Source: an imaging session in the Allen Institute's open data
# Motor cortex changes its cast when a mouse goes still, but not when the rule is reversed

In this session a mouse earned water through the summed fluorescence of more than two hundred neurons in its motor cortex. Near the end, the sign of that sum was reversed, so that every cell that had helped now hindered. The mouse promptly won 23 of its next 25 trials. Yet much the same neurons stayed active. The last rush of the water port toward the mouth is largely explained by a three-micrometre movement of the brain.

The active population did change, repeatedly, for another reason. When rewards dried up and the mouse went still, one set of cells fell nearly silent and a smaller set took over, leaving total activity almost unchanged. This patch of cortex followed what the animal was doing far more closely than what the rule demanded.

## The circuit and the experiment

Layer 2/3 of primary motor cortex combines input from sensory cortex and thalamus and passes it to the deeper neurons that command movement. A brain–computer interface makes reward depend directly on its activity. In the usual version of this task a single neuron moves a water port, and that neuron increases its activity within minutes while most neighbours change little (Daie and colleagues, 2026 preprint, PMC12991118).

Here the mouse was an 11-month-old, head-fixed female whose excitatory neurons expressed the calcium indicator jGCaMP8s. A field 625 µm across, 125 µm below the surface and so probably in upper layer 2/3, was imaged 19 times a second. Of 239 outlined cells, 223 remain after setting aside overlapping outlines and four at the edge of the image. Cell responses below have the field's shared background glow removed unless stated otherwise.

After a tone, the port had ten seconds to travel 10 mm to the mouth. It advanced when a weighted sum of the outlines exceeded a threshold, with about half the weights positive and half negative. The weights were not saved, but they can be recovered from the rig's output well enough to predict it on held-out trials. This was a noisy lever: roughly a third to a half of the sum's variance was frame-to-frame noise.

The recording covers 2.3 minutes without a task, four runs under the original rule and one under the reversed rule, with 72 rewards in 185 trials. The mouse's training history is unknown, but she licked a median of 0.08 s after the port arrived and clearly knew the apparatus. There is no pupil or body record here, so movement of the brain stands in for movement of the animal. All measurements come from this one session.

## 1. Stillness hands the circuit to different neurons

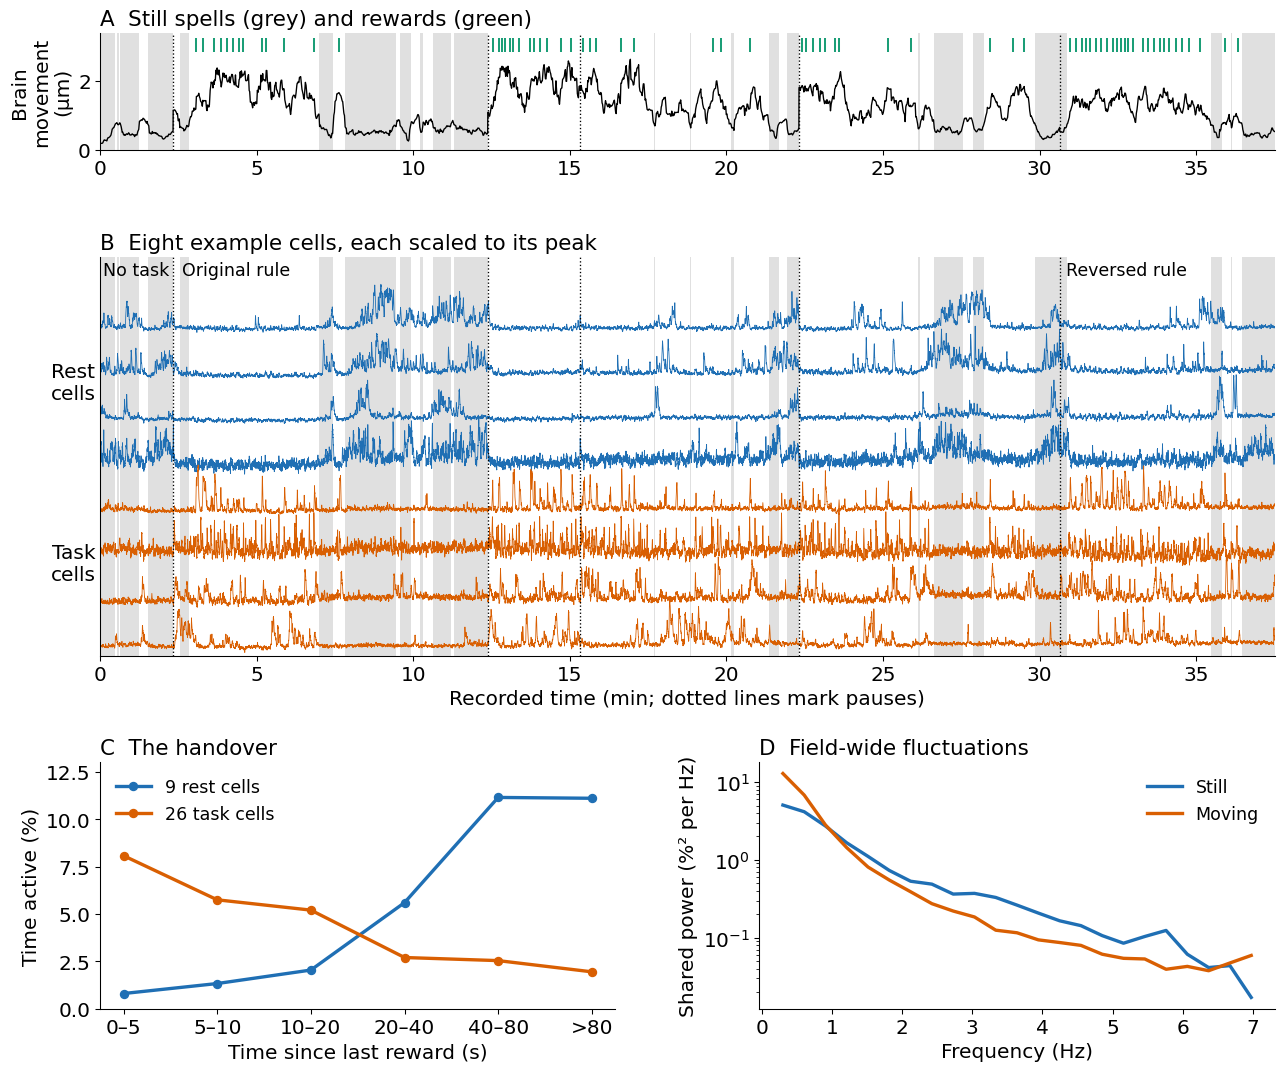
The mouse alternated between moving and long still spells, in which the brain shifted on average by less than 0.75 µm from one second to the next. Stillness took up 26% of task time, and four of the five runs ended in it (panel A). She won 72% of the first ten trials of each run and 27% of later ones, although a reset threshold at most restarts may have helped those good beginnings.

The average cell barely registered the change. It produced 0.54 large calcium events per minute during movement and 0.47 during stillness. That average hides an exchange (panel B). Among the 98 cells active enough to test, 26 "task cells" dropped from being active 5.6% of the time to 1.1%. Nine "rest cells" rose from 2.6% to 13.2%. Chance would put two or three cells in each group, and both groups changed three- to fourfold in runs not used to choose them. The nine rest cells supplied 7% of the population's active time during movement and 41% during stillness.

The handover typically came tens of seconds after the last reward (panel C). Rest cells were active less than 1% of the time just after a reward, 6% after 20–40 s without one, and 11% thereafter. They do not simply signal frustration. Before the task began, rest cells again favoured stillness (9.3% against 2.2%) and task cells movement (4.5% against 0.7%), although that period held only 23 s of movement.

The surrounding tissue changed too. Fluctuations at 2–5 Hz shared across the field carried 1.85 times more power during stillness, beyond all of 1,000 time-shifted comparisons (panel D). The background also brightened by about 5%, and the focal plane moved by up to about 4 µm. A change of focus is unlikely to explain the exchange of cells, because in the final run the plane moved the opposite way and the same groups still swapped.

Other work shows that cortical fluctuations at 3–6 Hz grow when mice disengage from a task (Current Biology, 2020, PMC7758730). In layer 5 of motor cortex, movement suppresses some neurons by reducing their voltage fluctuations and excites others through noradrenaline (Cell Reports, 2015, PMC4451462). A reasonable guess is that the same division holds near the surface: rest cells ride the synchronous fluctuations of low arousal, whereas task cells need drive that arrives with movement. Whether the mouse was drowsy or merely idle cannot be told.

## 2. Activity is sparse, and each cell has its own busy spells

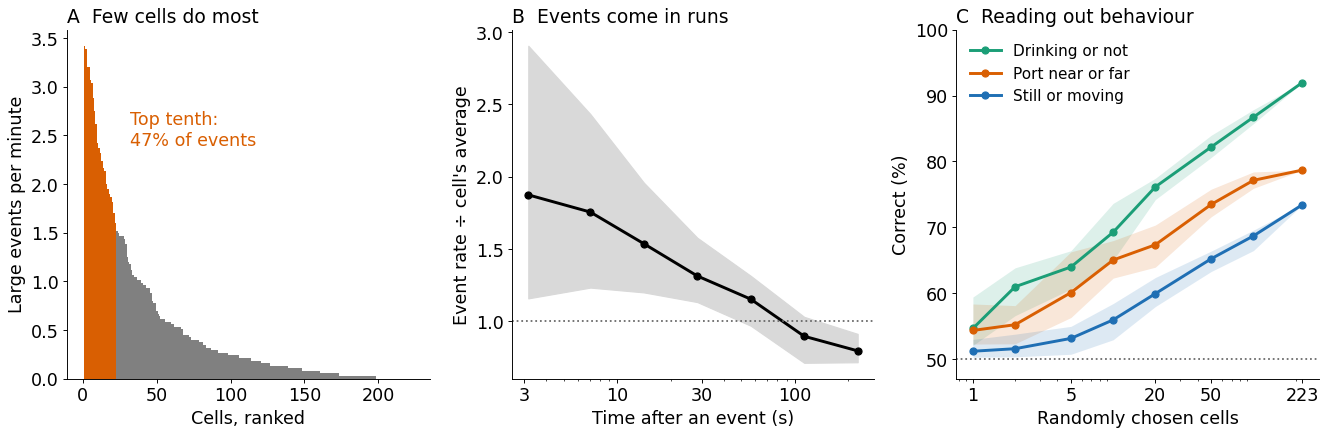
At a typical moment only three of the 223 cells were in a large calcium event, meaning a rise of roughly 40% or more. The median event raised fluorescence by 61% and lasted 1.2 s, and the longest lasted about 20 s. The cells produced 4,351 such events and only nine downward deflections of equal size, so these are not symmetrical noise. They probably reflect bursts, with most single spikes going unseen.

The median cell had one event every five minutes. The busiest tenth produced 47% of all events, and 25 outlines produced none in 37.5 minutes (panel A). Some of the quietest may hold little more than surrounding axons and dendrites.

Events also came in runs (panel B). Among the 66 most active cells, the event rate was 1.9 times the cell's average 2–5 s after an event and still 1.3 times the average after 20–40 s. Stillness and reward explain only part of this. With both accounted for, 31 of the 66 cells were more likely to be busy if they had been busy on the previous trial. The effect was modest, with a median correlation of 0.14, and gone after five trials, which argues against slow drift. It was also largely private: the median correlation between two cells' trial-to-trial fluctuations was zero.

These runs far outlast the typical calcium event. They could reflect slow changes in each cell's excitability, or inputs tied to particular postures that the mouse held for a while. They ride on a stable hierarchy: 17 of the 22 busiest cells in the first half of the session were also among the 22 busiest in the second.

## 3. One cell signals drinking as well as fifty random ones

Drinking could be told from other waking activity using half a second of fluorescence, tested on runs that the readout had never seen (panel C above). A random cell gave 55% correct, 20 cells gave 76%, 50 gave 82% and all 223 gave 92%, where chance was 50%. The best single cell, picked with hindsight, reached 83%. The whole population distinguished a near from a far port with 79% accuracy, and stillness from movement with 73%.

Much of the information about drinking and the port need not be neural. Brain displacement alone gave 82% and 72% for those two questions. The 74 outlines that almost never produced an event gave 83% and 79%. Adding cells therefore seems to help mainly by pooling weak, widespread signals, probably including movement.

The discrete events of the 66 most active cells, which are harder for motion to imitate, still gave 88% for drinking, 71% for the port and 72% for stillness. For drinking, one specialist carried most of this, and accuracy fell to 69% without it. The case for a neural signal is strongest for that cell and for stillness, which the near-silent outlines barely detected (58%).

## 4. A few cells fire as the port nears, and none clearly to the tone

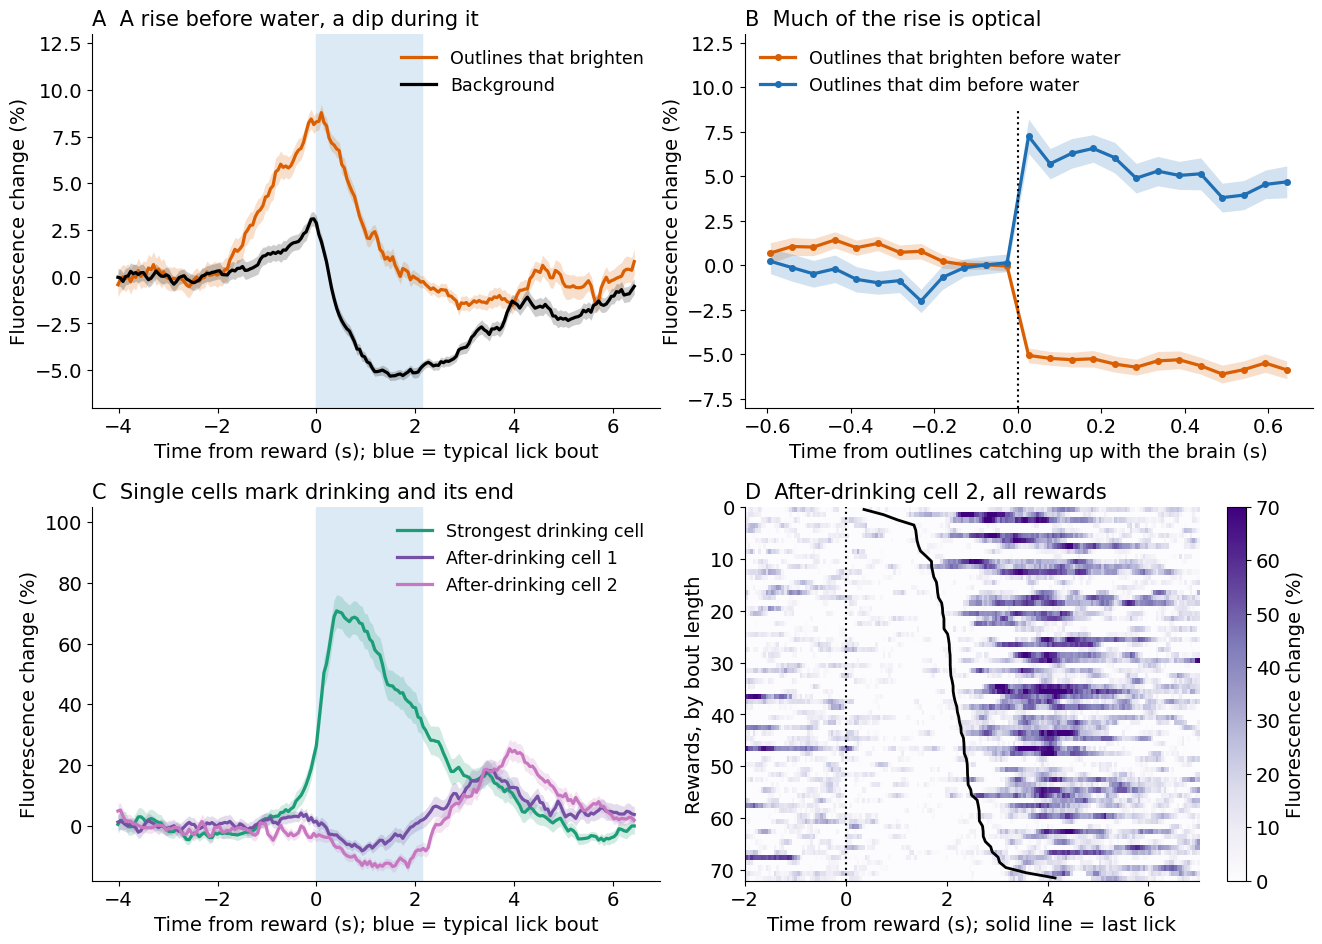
The start of a trial recruited almost nothing. The whole field brightened briefly, by about 1.5%, as the port withdrew. No individual cell brightened significantly at the withdrawal and tone on 64 trials that followed a failure while the mouse was moving. This contrasts with the many cue-modulated neurons reported in the single-neuron task, although weak responses would be missed here.

The port's approach changed the picture far more. About 40 outlines brightened by more than 5% in the last second before water, and 18 dimmed by as much. The rise reached half its height 0.9 s before reward and peaked as water arrived (panel A). It did not need water. On unrewarded trials, the same outlines were about 5% brighter with the port within 3 mm of its goal than with it far away, and the difference was positive in 33 of 39 trials.

Much of this signal is optical. The brain slid sideways as the port neared, on failed trials too, and the rig moved its outlines to follow only once every 1.1 s. When they caught up with a slide of more than 2 µm, the brightening group fell by 5% within a single frame and the dimming group jumped by 7% (panel B). Firing cannot explain a step timed by the rig. Brain movement predicts three-quarters of the rise before water and nine-tenths of the difference on unrewarded trials, although that estimate also takes in real movement-related firing.

About a dozen cells produced extra discrete events during the approach, and a few even of these show the optical step. The neurons that fire more at this time thus probably number a dozen or fewer, about 5% of the population.

Their likely drive is the mouse sensing the port and readying herself to lick. In the published apparatus, a pole on the port signals its approach to the whiskers. Touch, posture and expectation cannot be separated in this session.

## 5. Drinking dims the field while a few cells mark the bout and its end

Each reward brought about 2.1 s of licking at 7.3 licks per second. Despite this vigorous movement, the field went dim. The background peaked at the rewarded lick and fell by about 9% over 1.5 s, to 5% below its level before the approach (panel A above). Half the fall took under half a second, and it occurred on 71 of 72 rewards. With background left in, 170 cells were dimmer during drinking than early in the trial and only seven were brighter. Brain movement could account for a fifth to a half of the dip.

Four cells went the other way and produced extra events. One was active on 89% of rewards, brightening by 73% on average (panel C). It gave about a third of that response when the mouse licked a dry port. Those bouts were also sparser, so the cell may prefer either water or sustained licking.

Five cells produced extra events 3–5 s after reward, a window that includes the port's withdrawal for the next trial at about 3.7 s. The two most reliable usually switched on before that, about 0.6 and 0.9 s after the last lick. They started later when the bout ran longer (rank correlation 0.49 for each; panel D), so they seem to mark the end of drinking more than a fixed delay from water. The circuit thus passes through approach, drinking and aftermath, with only a handful of cells clearly marking each.

Movement need not excite superficial motor cortex. In the whisker motor area, about half of layer 2/3 neurons reduce their firing when whisking begins (Sreenivasan and colleagues, 2016, PMC5196025). My guess is that this field serves the movements leading up to drinking and loses its drive once rhythmic licking takes over. Blood vessels can also change fluorescence without any calcium signal (Yogesh and colleagues, 2025, PMC12119086), and they may contribute to this dip and to the brightening during stillness.

## 6. The same cells stayed busy when the rule was reversed

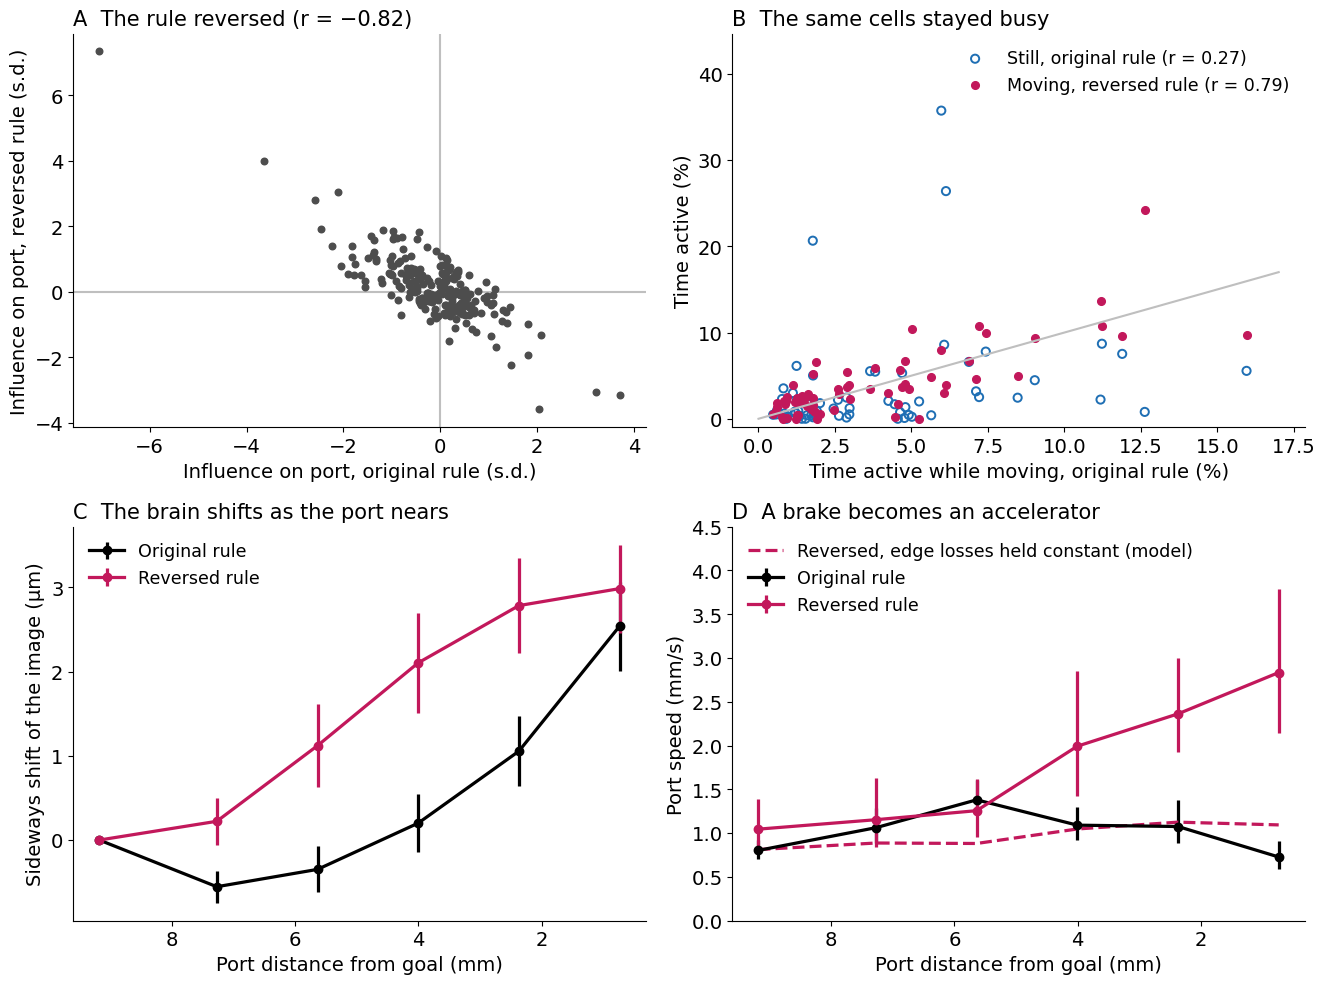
The reversal was real. The cells' influences on the port, estimated separately before and after, correlated at −0.82 (panel A). Success rose from 46 of 147 trials to 26 of 38, with the first reward on the second reversed trial. It then faded, as in most runs, to three of the last 13.

A circuit that had learned the reversal should have changed which cells were active. Instead, while the mouse was moving, the activity levels of the 66 busiest cells correlated at 0.79 across the reversal (panel B). Earlier and later runs under the unchanged rule gave 0.71, whereas moving and stillness gave only 0.27. The strongest drinking cell responded to 85% of rewards before reversal and 92% afterwards.

Stability in the last second before reward is less certain. The pattern of brightening and dimming correlated at about 0.7 between rules, but brain movement predicts most of that pattern, and the remainder hardly correlated at all. The pattern of discrete events gave 0.54, against 0.64 under the unchanged rule.

A small change could hide here, but the evidence for one is weak. Leaving out the four edge outlines, the weighted sum moved slightly in the newly rewarded direction compared with the preceding run (p = 0.03 across trials). The shift was no larger than those between earlier runs and did not grow with practice.

The reversal also came with a pause and a new, apparently easier threshold. While still far away, with the mouse moving, the port advanced at 1.1 mm/s, against 0.7–0.9 mm/s in three of the four earlier runs. The remaining run was easier still, at 1.4 mm/s, and yielded 13 rewards in 17 trials. Better performance therefore need not mean neural learning.

The stability probably reflects inputs tied to the same movements and the same licking under both rules. A noisy sum of hundreds of opposing weights may also give any one synapse too little feedback to learn from in seven minutes. This session says nothing about what days of practice could achieve.

## 7. The mouse's own movement turned from a brake into an accelerator

One difference between the rules needs more than an easy threshold. Far from the mouth, the port moved at similar speeds before and after reversal, 0.9 and 1.1 mm/s. Over the last 1.3 mm, it slowed to about 0.75 mm/s under the original rule and raced at nearly 2.9 mm/s under the reversed one (panel D). Of trials that came that close, 24 of 70 failed before reversal and none of 26 afterwards.

The link appears to be mechanical. As the port neared, the brain slid sideways by almost 3 µm under both rules, presumably as the mouse prepared to lick (panel C). Added to a slow drift of more than 10 µm over the session, this pushed the four edge outlines out of view, and the rig behaved as though their fluorescence were zero. By the last two runs one was lost for good, while three came and went with each movement. All four had positive weights. Under the original rule, getting ready to drink therefore lowered the sum and held the port back. After reversal, the same act pulled it in.

A model built from the recovered weights reproduces the final rush, at 2.8 mm/s. With the losses at the edge held constant, it gives only 1.1 mm/s. Holding them constant removes just part of the original slowing, so other signals contributed to the brake.

The mouse may still have learned something. After reversal the brain began to shift earlier, reaching about 2 µm with the port 4 mm away, against almost none before. She may have discovered that moving early paid. Alternatively, moments of movement now simply carried the port forward. If there was learning, the evidence points more to a change in when she moved than to a new pattern among these neurons.

## What this says about the circuit

In this mouse, upper layer 2/3 was a sparse network whose activity shifted on three timescales. Small groups marked approach, drinking and its end over seconds. Individual cells passed through busy spells over tens of seconds. Task cells and rest cells traded places over spells of a minute or so as the animal engaged and withdrew. Reversing the reward rule left much the same cells active. Learning in such a circuit may have to start from the few cells that posture and arousal make available at the time.

